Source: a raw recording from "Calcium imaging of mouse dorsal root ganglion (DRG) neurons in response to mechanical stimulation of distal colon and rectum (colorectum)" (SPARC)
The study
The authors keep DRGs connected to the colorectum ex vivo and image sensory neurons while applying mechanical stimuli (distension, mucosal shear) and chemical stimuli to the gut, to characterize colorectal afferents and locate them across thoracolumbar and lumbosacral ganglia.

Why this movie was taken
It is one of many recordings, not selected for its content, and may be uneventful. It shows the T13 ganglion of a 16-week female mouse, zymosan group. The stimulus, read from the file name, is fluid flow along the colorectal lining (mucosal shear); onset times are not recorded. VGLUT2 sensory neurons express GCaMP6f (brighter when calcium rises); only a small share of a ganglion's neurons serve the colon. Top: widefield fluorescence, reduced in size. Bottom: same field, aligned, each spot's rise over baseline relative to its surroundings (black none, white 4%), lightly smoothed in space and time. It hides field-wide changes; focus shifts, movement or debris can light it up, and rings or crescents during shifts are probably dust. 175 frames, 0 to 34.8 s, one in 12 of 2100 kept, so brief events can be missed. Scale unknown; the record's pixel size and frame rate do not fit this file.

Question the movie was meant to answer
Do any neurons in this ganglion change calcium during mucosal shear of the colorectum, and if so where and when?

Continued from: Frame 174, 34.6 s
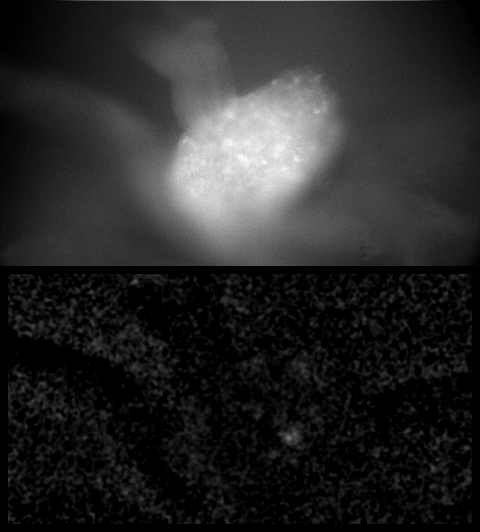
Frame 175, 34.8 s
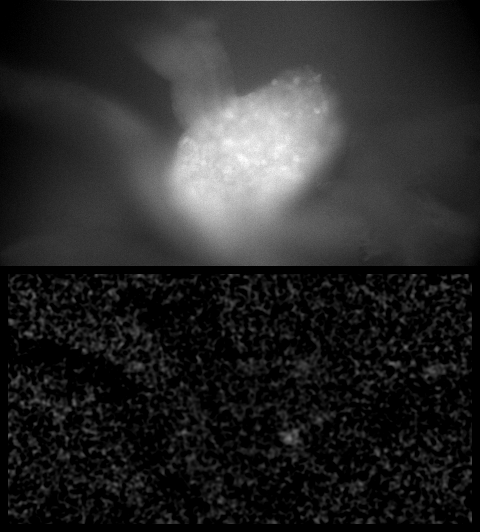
The late-starting cell or cells in the lower ganglion still hold their calcium signal as the recording ends, so their firing, if that is the source, has not visibly stopped. The patch is at least as bright at 34.8 s as at 34.6 s. The dimming of the rest of the field recovers only slightly, and the final map is noisier, so the apparent narrowing of the dark band says little about the tissue.

Over the whole movie, a handful of T13 neurons probably raised their calcium: a brief upper-edge event at the start, an upper-ganglion cell that was weakly active from 2.4 s and fired in three bouts, and then staggered, more sustained activity in up to four sites from about 22 s. The ganglion shifted near 5.5 s and jumped back at 27.3 s, which may bracket the flow. If so, some activity preceded it, the busiest stretch fell in its later part, and the last site outlasted it. Shear could have recruited a few afferents with long delays, but with no stimulus mark or repeat trial, spontaneous firing explains the pattern as well. Most of the ganglion showed no detectable response.

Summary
VGLUT2 neurons in T13 carry spikes from peripheral endings toward the spinal cord. When spikes invade a cell body, calcium enters and GCaMP6f brightens; pumps and stores then clear it. Most somata showed no detectable change. A cell near the upper edge gave a probable brief transient (until about 2 s) and a weaker one (3.6-4.2 s). One upper-ganglion neuron was active repeatedly: weakly from 2.4 s, in bouts at 8.6-12.5 s and 18.6-21 s, and for longest from 22.8 to 32.4 s. A lower-ganglion neuron rose weakly from 16.4 s, climbed from 21.4 s, peaked at 24-26 s, then fell to about 40% and faded after 33 s. A second upper cell fired once (22.8-25 s). A blurred site beside the lower neuron rose at 26.2-27.2 s and was still raised at 34.8 s, probably through continued spiking. The ganglion shifted near 5.5 s, rocked until about 12 s, and jumped back at 27.3 s; marginal and flank signals at 6.4-8.8 s belong to that rocking. From 33 s the whole field dimmed, which produced the dark band along the cord.

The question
The movie answers this partly. A few T13 neurons probably changed calcium. The strongest evidence is 22.4-32 s, when two upper and two lower sites rose and, in three of them, fell on separate schedules, without following the jump at 27.3 s. The upper-ganglion bouts at 8.6-12.5 and 18.6-21 s are also reasonable, because they recur at one fixed soma; the upper-edge and flank signals are less secure. Whether shear caused any of this is not settled. Stimulus times are not recorded, but the tissue shifts at about 5.5 and 27.3 s may bracket the flow: another shear recording of this ganglion shifts at nearly the same times, with three neurons rising just after the first shift, and a distension recording shifts in four steps of about five seconds. On that reading two cells were active before flow, clear responses came late, and one site outlasted it, so spontaneous firing remains a strong alternative. None of the five sites lit up in that distension recording, made in the same focal plane, although other cells did. Brief, deep or field-wide signals could be missed.

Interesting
1. The sites silent in the distension recording would fit mucosal afferents, which in lumbosacral ganglia answer luminal flow but not distension (PMC6513768). Neurons unrelated to the colon and firing spontaneously would look the same. Confidence is low. Repeated, time-marked flow and distension steps in one plane would test it.

2. Activity fell into two close pairs. In mice, colonic inflammation increases gap-junction coupling among satellite glia and, in some cases, between neurons (PMC4602093), so one cell might help recruit its neighbour. Against this, the upper repeater fired two earlier bouts without its neighbour. Chance clustering or scattered light is at least as likely; confidence is low. A gap-junction blocker and untreated controls would test it.

3. The late lower site was still raised more than seven seconds after the possible end of flow. It could be afterdischarge in a sensitized afferent, unrelated firing, or slow focus drift. Confidence is low to moderate. Prolonged, staggered signals also occur under shear in a saline-treated mouse's T12 ganglion, so zymosan need not be involved. Longer recordings past flow offset, a calcium-insensitive reference fluorophore, and blocking conduction between colon and ganglion would separate these.

